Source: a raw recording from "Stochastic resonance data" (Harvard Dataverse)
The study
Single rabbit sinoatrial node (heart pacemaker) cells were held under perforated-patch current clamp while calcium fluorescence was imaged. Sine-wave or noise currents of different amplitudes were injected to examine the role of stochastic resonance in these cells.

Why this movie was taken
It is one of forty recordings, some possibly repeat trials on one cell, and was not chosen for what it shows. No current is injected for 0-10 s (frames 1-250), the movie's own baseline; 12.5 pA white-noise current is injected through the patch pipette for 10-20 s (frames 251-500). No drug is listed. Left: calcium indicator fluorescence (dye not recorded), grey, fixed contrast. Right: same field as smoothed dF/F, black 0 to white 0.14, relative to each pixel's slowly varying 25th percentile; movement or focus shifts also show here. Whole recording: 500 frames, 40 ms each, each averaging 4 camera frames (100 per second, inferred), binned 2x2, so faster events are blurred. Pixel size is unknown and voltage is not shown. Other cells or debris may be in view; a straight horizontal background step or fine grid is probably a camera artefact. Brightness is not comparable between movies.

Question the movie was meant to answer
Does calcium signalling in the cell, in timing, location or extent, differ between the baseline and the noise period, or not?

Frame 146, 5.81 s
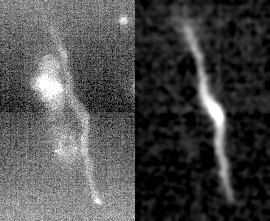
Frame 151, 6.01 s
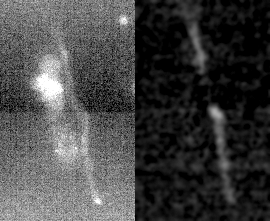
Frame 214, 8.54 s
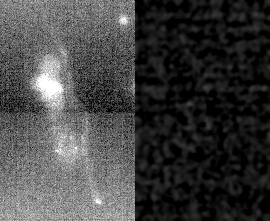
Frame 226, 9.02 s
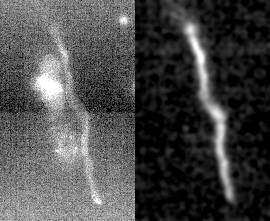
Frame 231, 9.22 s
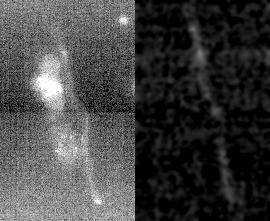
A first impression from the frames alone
Local releases are strong just after a beat and weaken until the next, so each beat may recharge the local releases. Seen: after the 5.8 s beat the local releases shrink in order (6.37 s strong, 7.25 s weaker, 8.06 s weakest). After the 9.0 s beat the 9.58 s release is strong, and those from 10.5 s are about a third to a half of the usual strength. After the 14.05 s beat the 14.59 s release is strong, 15.63 s moderate, and those at 16.83 and 17.68 s compact. After the 18.7 s beat the 19.88 s release is strong again. Established: calcium entry during action potentials helps load the sarcoplasmic reticulum. Inference: without beats the store, or its release gain, runs down within one or two cycles, making further beats less likely, and a beat resets it. This would largely explain why local releases look smaller under noise, since more of them fall late in a lapse, without any direct effect of current. It is puzzling that beats at 9.0, 14.05 and 18.7 s still arise late in lapses, when releases should be weakest.

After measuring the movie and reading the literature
First calcium release after a beat often largest
In one rabbit heart pacemaker cell, the first local calcium release after a beat was the largest in 4 of 6 pauses, but later releases did not shrink steadily and a large one came back without a new beat, so recharging by the beat is possible but untested.

A pacemaker cell that skips beats still makes local calcium releases, here at a bend in mid-cell. The first reader saw these as strong after a beat and fading until the next, and proposed that each beat recharges the store. The tests that would decide this, store content by caffeine and voltage, cannot be run on the movie.

The releases are genuine: raw and processed panels agree (r=0.995) and an off-cell control is nearly flat. The sizes the reader listed are broadly right in three pauses: 918, 629, 183 px; 902, then at most 459; 621, then at most 473, repeated in raw fluorescence.

As a rule it is weaker. Over all six pauses with two or more releases, in two recordings of one cell, the first is largest in four. The two exceptions are 44 then at least 666 px, and 361 then 815 px. Steady decline occurs in one of three long pauses of 593, and pooled rank tests are mostly not significant (p=0.12 at the main setting; 0.03-0.33 across settings). Without first releases there is no trend. Recording 599, the same cell, does not clearly replicate it: 803 then 632 px in dF/F, but 935 then 948 in raw. Recording 596 goes the other way.

A clear counterexample comes at 8.86 s: after the weakest baseline release, and with no beat between, a strong release starts at the bend and leads into the beat. Releases can recover without a beat, which also removes the reader's puzzle about late beats. It exposes a selection effect: large late releases may become beats and leave the local tally.

Four first releases begin 0.56 s after beat onset, near the delay at which bend-led releases precede ordinary beats at short intervals. The simplest reading, an inference, is that they are the normal diastolic release that failed to ignite a beat, wide because the beat has just synchronised the sites and supplied calcium. Run-down remains possible. Whole-cell transients after 3-5 s pauses are not clearly smaller, though the lowest flank value follows a long pause and calcium entry contributes.

That timing alone explains smaller releases under noise is not established: at matched delays the one noise pause is smaller (621 vs 902-1206 px), while a later truncated event is large.

The nearest paper, PMC3695077, reports releases growing through normal diastole and names refilling as a determinant; that beats refill the store is standard. The source paper mentions store loading as a possible memory but, in the passages read, does not order releases by time since a beat. This is a modest, one-cell instance of known coupled-clock behaviour.

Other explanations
Probabilities overlap where causes can coexist.
1. Store run-down reset by each beat (reader's version), about 20%. For: first-largest in 4 of 6 lapses; silence late in the 599 lapse; pre-beat release before the 14.03 s beat is small (299 px). Against: no decline after first events, recovery at 8.86 s, transients preserved, 599 mixed, 596 opposite.
2. Chance ordering of variable releases in few lapses, about 20%. For: pooled rank tests mostly not significant. Against: first events in three 593 lapses are well above their followers in both panels.
3. Survivorship, contributing, about 35%: large late releases become beats and leave the local tally. For: 8.86 s leads into a beat; counting pre-beat releases weakens the rank trend to p=0.35. Against: does not explain why equally large early events fail to ignite, nor the silence in 599.
4. Voltage drift after a beat, about 15%; untestable here, voltage withheld.
5. Direct effect of noise making releases smaller: not excluded, about 15% as sole cause. At matched delay, noise 0.071/621 px vs baseline 0.090-0.095/902-1206 (first) and 0.046/473 vs 0.066/629 (second). One noise lapse only, and it followed a 5 s pause; the 19.88 s event (>=666 px, truncated) goes the other way. The claim that timing 'largely explains' smaller noise releases is therefore not established.
6. Imaging artefact, below 5% for the events themselves. dF/F uses a rolling 25th percentile, smoothing and clipping at 0.14; frames average 4 camera frames and the stack may be time-filtered. These could alter close rankings (they do in 599, 803/632 vs raw 935/948) but not the large 593 differences, which the raw panel repeats (985/643/205; 933 vs 192-534; 630 vs 341-515). 40 ms averaging could blur brief events. The movie's end cuts the 19.88 s event.

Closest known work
PMC3695077 (opened, passages), the nearest. Rabbit SAN cells, 2D camera plus perforated patch. Same: releases timed from the preceding transient, with SR refilling and calcium influx via L-type current named as determinants. Differs: regular cycles, releases growing larger later in diastole. Left as new: only the ordering of releases within missed-beat pauses of one cell, not significant as a steady decline.
PMC13174630 (source, opened in part). Same dataset; SR loading proposed as firing memory; no size-versus-time-since-beat analysis seen.
PMC8997967 (opened, passages). States that AP calcium influx refills the SR and sets the load for the next local releases, which is the reader's mechanism; dormant mouse cells have about sixfold fewer releases at equal SR load.
PMC8063038 (opened, passages). Dormant guinea-pig cells: missed APs preceded by failed escalation of the release ensemble; SR content similar in dormant and firing cells.
PMC3362629 (opened, passages). Ensemble release correlates with SR load (r2=0.97) under mitochondrial drugs; chronic, not beat by beat.
PMC4337365 (opened, passages). Review: I_f block indirectly suppresses calcium cycling.
PMC10150214 (opened, passages): nothing relevant found.
Recalled lead, not tested: voltage-clamp studies of damping local releases after the last action potential; not found in open searches.

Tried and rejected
Overall correlation with time since beat (rho=-0.75, p=0.001) is driven by first events and pools dependent events; it vanishes without them. The four-lapse test (p=0.007 and 0.048) was selective and is withdrawn in favour of all lapses, three thresholds, the raw panel and pre-beat releases. Replication in 599 was claimed from dF/F and is withdrawn because raw areas are equal. Resting fluorescence was not used as a store proxy. Whole-cell dF/F transients partly saturate (up to 19% of pixels), so raw values were preferred. 586 and 605 were not pooled: overlapping transients and noise timing make order ambiguous. The first script failed on a missing module.

